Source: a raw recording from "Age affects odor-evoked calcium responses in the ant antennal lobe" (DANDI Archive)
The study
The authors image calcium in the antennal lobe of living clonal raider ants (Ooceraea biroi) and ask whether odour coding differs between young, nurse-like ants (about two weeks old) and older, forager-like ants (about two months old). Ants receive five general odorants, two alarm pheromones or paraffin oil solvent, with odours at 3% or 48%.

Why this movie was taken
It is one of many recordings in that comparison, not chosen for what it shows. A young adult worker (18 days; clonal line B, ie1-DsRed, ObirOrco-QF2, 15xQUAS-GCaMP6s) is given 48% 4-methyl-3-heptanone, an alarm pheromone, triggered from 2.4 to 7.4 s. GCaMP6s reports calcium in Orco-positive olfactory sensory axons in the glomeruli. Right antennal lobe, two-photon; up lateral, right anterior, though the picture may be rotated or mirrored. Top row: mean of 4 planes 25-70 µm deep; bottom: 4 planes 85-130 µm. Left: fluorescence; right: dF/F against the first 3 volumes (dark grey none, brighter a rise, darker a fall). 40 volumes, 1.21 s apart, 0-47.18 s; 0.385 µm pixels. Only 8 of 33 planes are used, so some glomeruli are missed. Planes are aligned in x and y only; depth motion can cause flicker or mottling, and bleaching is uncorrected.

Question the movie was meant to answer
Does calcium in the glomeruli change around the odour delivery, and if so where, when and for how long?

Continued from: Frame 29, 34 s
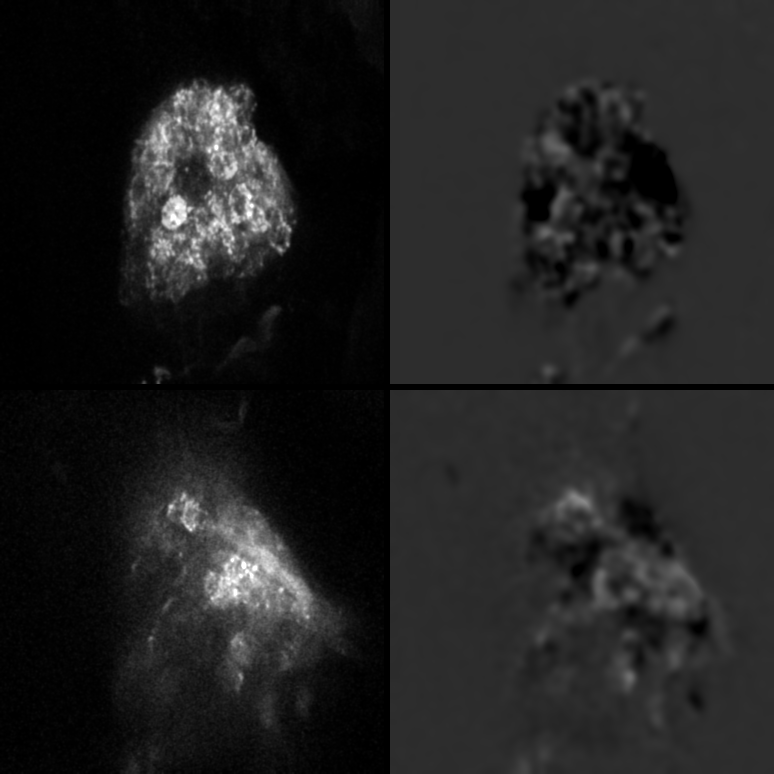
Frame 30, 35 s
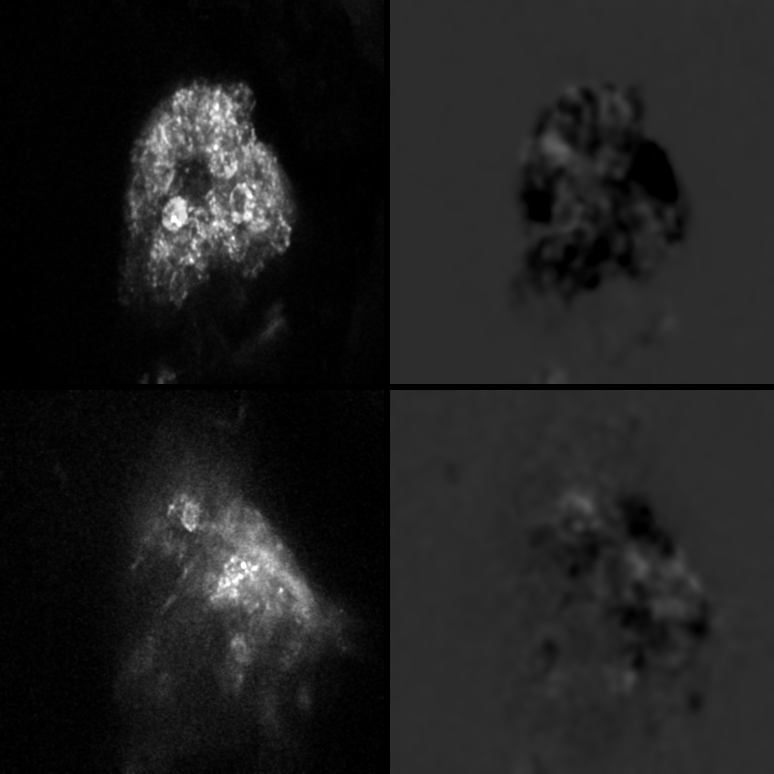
The antennal lobe shifts again within one volume, almost 28 s after pheromone delivery ended, and its deep signals weaken together, much as at 19 s. The ring candidate fades to a faint partial outline, the beaded cluster loses its raised rim and several beads, and the elongated structure's end dims. Falling calcium after a burst could contribute, but GCaMP6s would probably decay more slowly and would not change which beads are visible. In the same volume a shallow ring glomerulus sharpens and glomeruli near the elongated structure's end darken, so displacement is the better explanation.

The structure outside the lobe returns nearly to baseline, yet the large shallow dark region stays about 35% below its starting level and the deep marginal dark band persists. If they were only displaced tissue they should have moved back with it; lasting inhibition of the shallow region's axons remains the more likely reading. The marginal patch is at about 22%, less than half its peak, and still declining smoothly.

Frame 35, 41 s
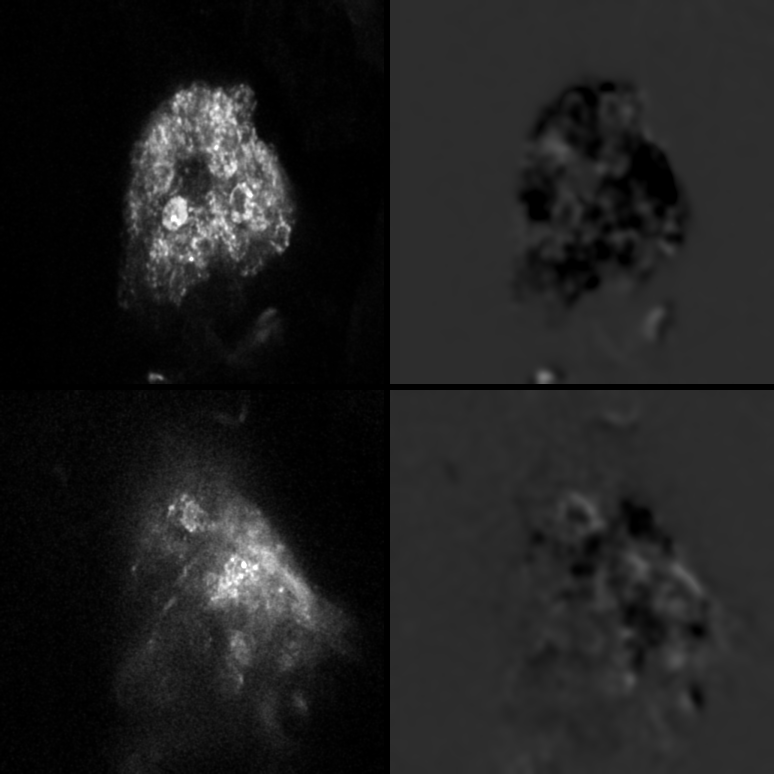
The pheromone response has largely run down about 34 s after delivery ended, while the antennal lobe keeps moving. The shallow marginal patch falls to roughly 15% above baseline, the fainter deep spot returns to baseline by 39 s, and the elongated structure's body is at or below baseline. Odour-driven firing has therefore probably stopped in the deep axons and is close to ending in the patch.

At 38 s the beaded cluster regains its raised rim, the axon bundle brightens and the ring candidate gains a bright arc, while much of the shallow lobe darkens. The cluster's rise is largely gone one volume later, too fast for GCaMP6s to clear after a strong burst. Tissue passing through the planes explains this better, especially as the structure outside the lobe thickens at 38 s, stretches at 39 s and shortens again by 41 s. The ring candidate stays raised from 38 s but changes from an arc to a fuller ring, then to a bright rim around a dark core, which activity alone would not redraw.

The large shallow dark region lightens slightly, from about 38 to 33% below baseline, even as bleaching probably dims the lobe around it, so some recovery may have begun.

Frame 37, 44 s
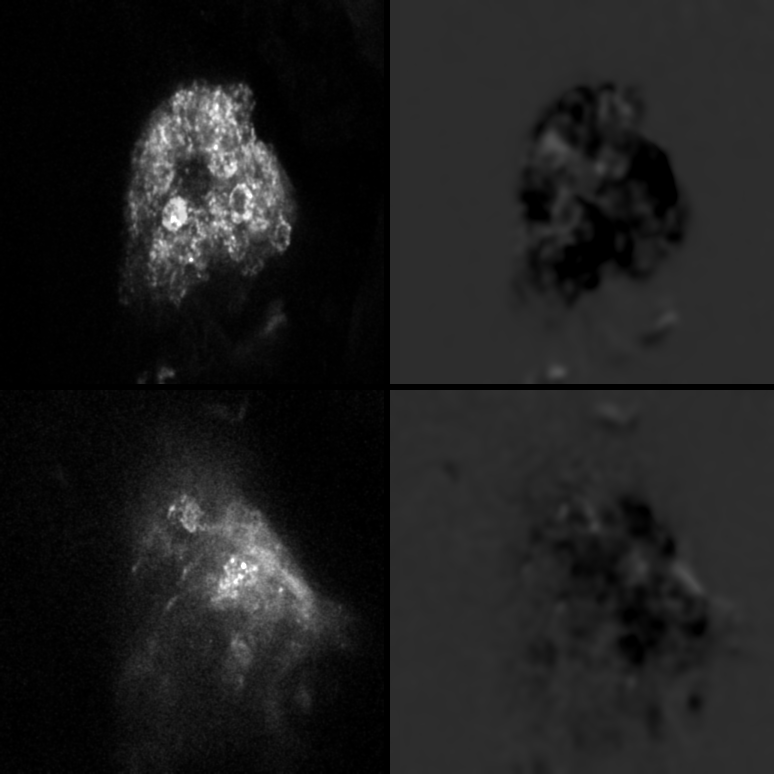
The antennal lobe moves into another dim arrangement about 36 s after pheromone delivery ended, much like the one at 35 s. In the deeper planes, the ring candidate's rim weakens at 42 s and breaks into faint fragments by 44 s, while the elongated structure's far end fades and darkening spreads around the beaded cluster. This two-volume decline is slow enough for some calcium clearance from the ring's axons. However, a shallow ring glomerulus sharpens, glomeruli near the elongated structure's end merge into a darker area, and the structure outside the lobe changes shape, so displacement is the better explanation. Bleaching may add to the dimming, but is usually more gradual and would not redraw outlines.

The axon bundle's edge dims at 42 s and partly returns, giving no sign of sustained input. The large shallow dark region lies about 32% below baseline, slightly less than before. The marginal patch keeps a residual rise of about 15% and is slightly clearer as its surroundings darken. It has faded smoothly from about 50%, so this is probably the slow tail of its odour response.

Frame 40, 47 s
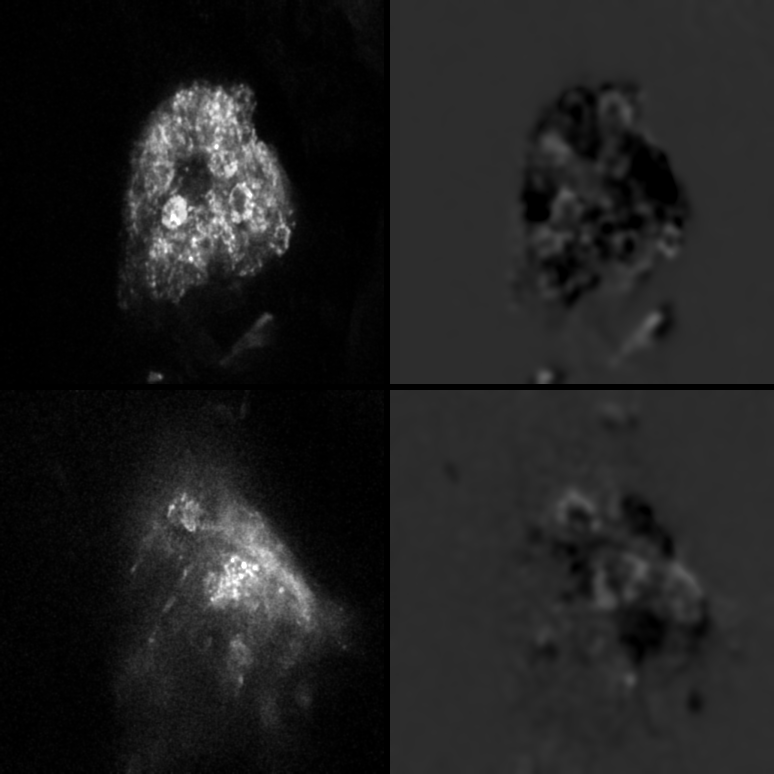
The antennal lobe moves out of its dim arrangement almost 40 s after pheromone delivery ended, and its deep structures sharpen together. After little change at 45 s, the beaded cluster regains its raised rim at 46 s and shows more beads, the axon bundle's rise broadens and the elongated structure's far end brightens. The ring candidate returns as a rim around a dark core, clearer by 47 s, which weakens the calcium clearance I allowed at 44 s. A spontaneous burst could brighten these axons, but shallow darkening also breaks up into small rings and the structure outside the lobe lengthens, so displacement remains the better explanation.

Beneath this movement, the shallow marginal patch is still about 15% above baseline, while the fainter deep spot and the elongated structure's body have returned to baseline or slightly below. The large dark region remains 30 to 34% down. 4-Methyl-3-heptanone was therefore followed by a long-lasting rise in a few groups of sensory axons and a lasting fall in another. Most shallow glomeruli only flickered with movement, and most planes are not shown, so other responders may have been missed.

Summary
In the antennal lobe, sensory axons carry odour-driven spikes into glomeruli; calcium entering their terminals brightens GCaMP6s. At 0 s no glomerulus stood out. From 5 s, during pheromone delivery, a shallow marginal patch rose in one volume to 23% above baseline. It peaked near 50% at 8-11 s, then declined smoothly, reaching about half its peak near 30 s and about 15% at 47 s. In the deeper planes an elongated glomerulus or pair rose to 40-55% by 8-15 s and was near baseline by 27-30 s; a fainter spot beside it followed, reached about 50% at 10-17 s and was back to baseline by 39 s. A sharply bounded shallow region darkened steadily, to about 40% below baseline by 16 s, and stayed 30-40% down apart from brief lightening at 24 and 33 s. The tissue also moved throughout, including before the odour, which made the ring candidate, beaded cluster, axon bundle and elongated structure's tip flicker. Bleaching probably adds to the slow dimming of the lobe.

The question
Yes: fluorescence changes around delivery in a few places, and the change outlasts the odour by tens of seconds. The shallow patch and the two deep sites rise; the large shallow region and a smaller one below the patch fall. I am fairly confident that the rises are odour responses. Another trial of this ant with the same pheromone shows the same map of rises and falls (correlation about 0.86 in the shallow planes and 0.80 in the deeper ones, 7-16 s). The patch and fainter deep spot also decay smoothly through the lobe's jumps. The elongated structure's body is a response with movement added; its tip is mostly movement. A modest rise of 20-30% in the axon bundle and ring is less certain. The shallow lobe is not broadly activated; the deeper planes rise by about 10% on average. No solvent trial was available to me, so a response to the air pulse is not excluded, and unsampled glomeruli may also respond.

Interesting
1. The large dark region may be axons with high resting activity that the pheromone silences; it starts among the brighter parts of the lobe. In fruit flies, some odours close receptor channels and lower sensory calcium [PMC5676773]. It darkens in both trials of this pheromone and begins bright each time, which argues against chance displacement and permanent bleaching. Confidence is moderate: its decline starts around the trigger, before the patch rises, so adaptation to the light or an effect of the air pulse could contribute. Solvent trials with longer baselines, and blocking GABA receptors to test presynaptic inhibition, would separate these.

2. The rises long outlast a 5 s odour, and glomeruli recover at different rates. Lingering pheromone or prolonged firing could each do this. Prolonged responses occur in fruit fly sensory axons [PMC5960692]. Recording odour at the antenna together with spikes would decide. Confidence is high in the duration, low in the cause.

3. The related alarm pheromone 4-methyl-3-heptanol, given to this ant in another trial, did not give the same shallow patch and brightened two neighbouring deep sites. The two compounds evoke slightly different alarm behaviour [PMC9941220], so partly different inputs are plausible. Confidence is low, because the lobe was tilted differently; aligning all 33 planes would test it.

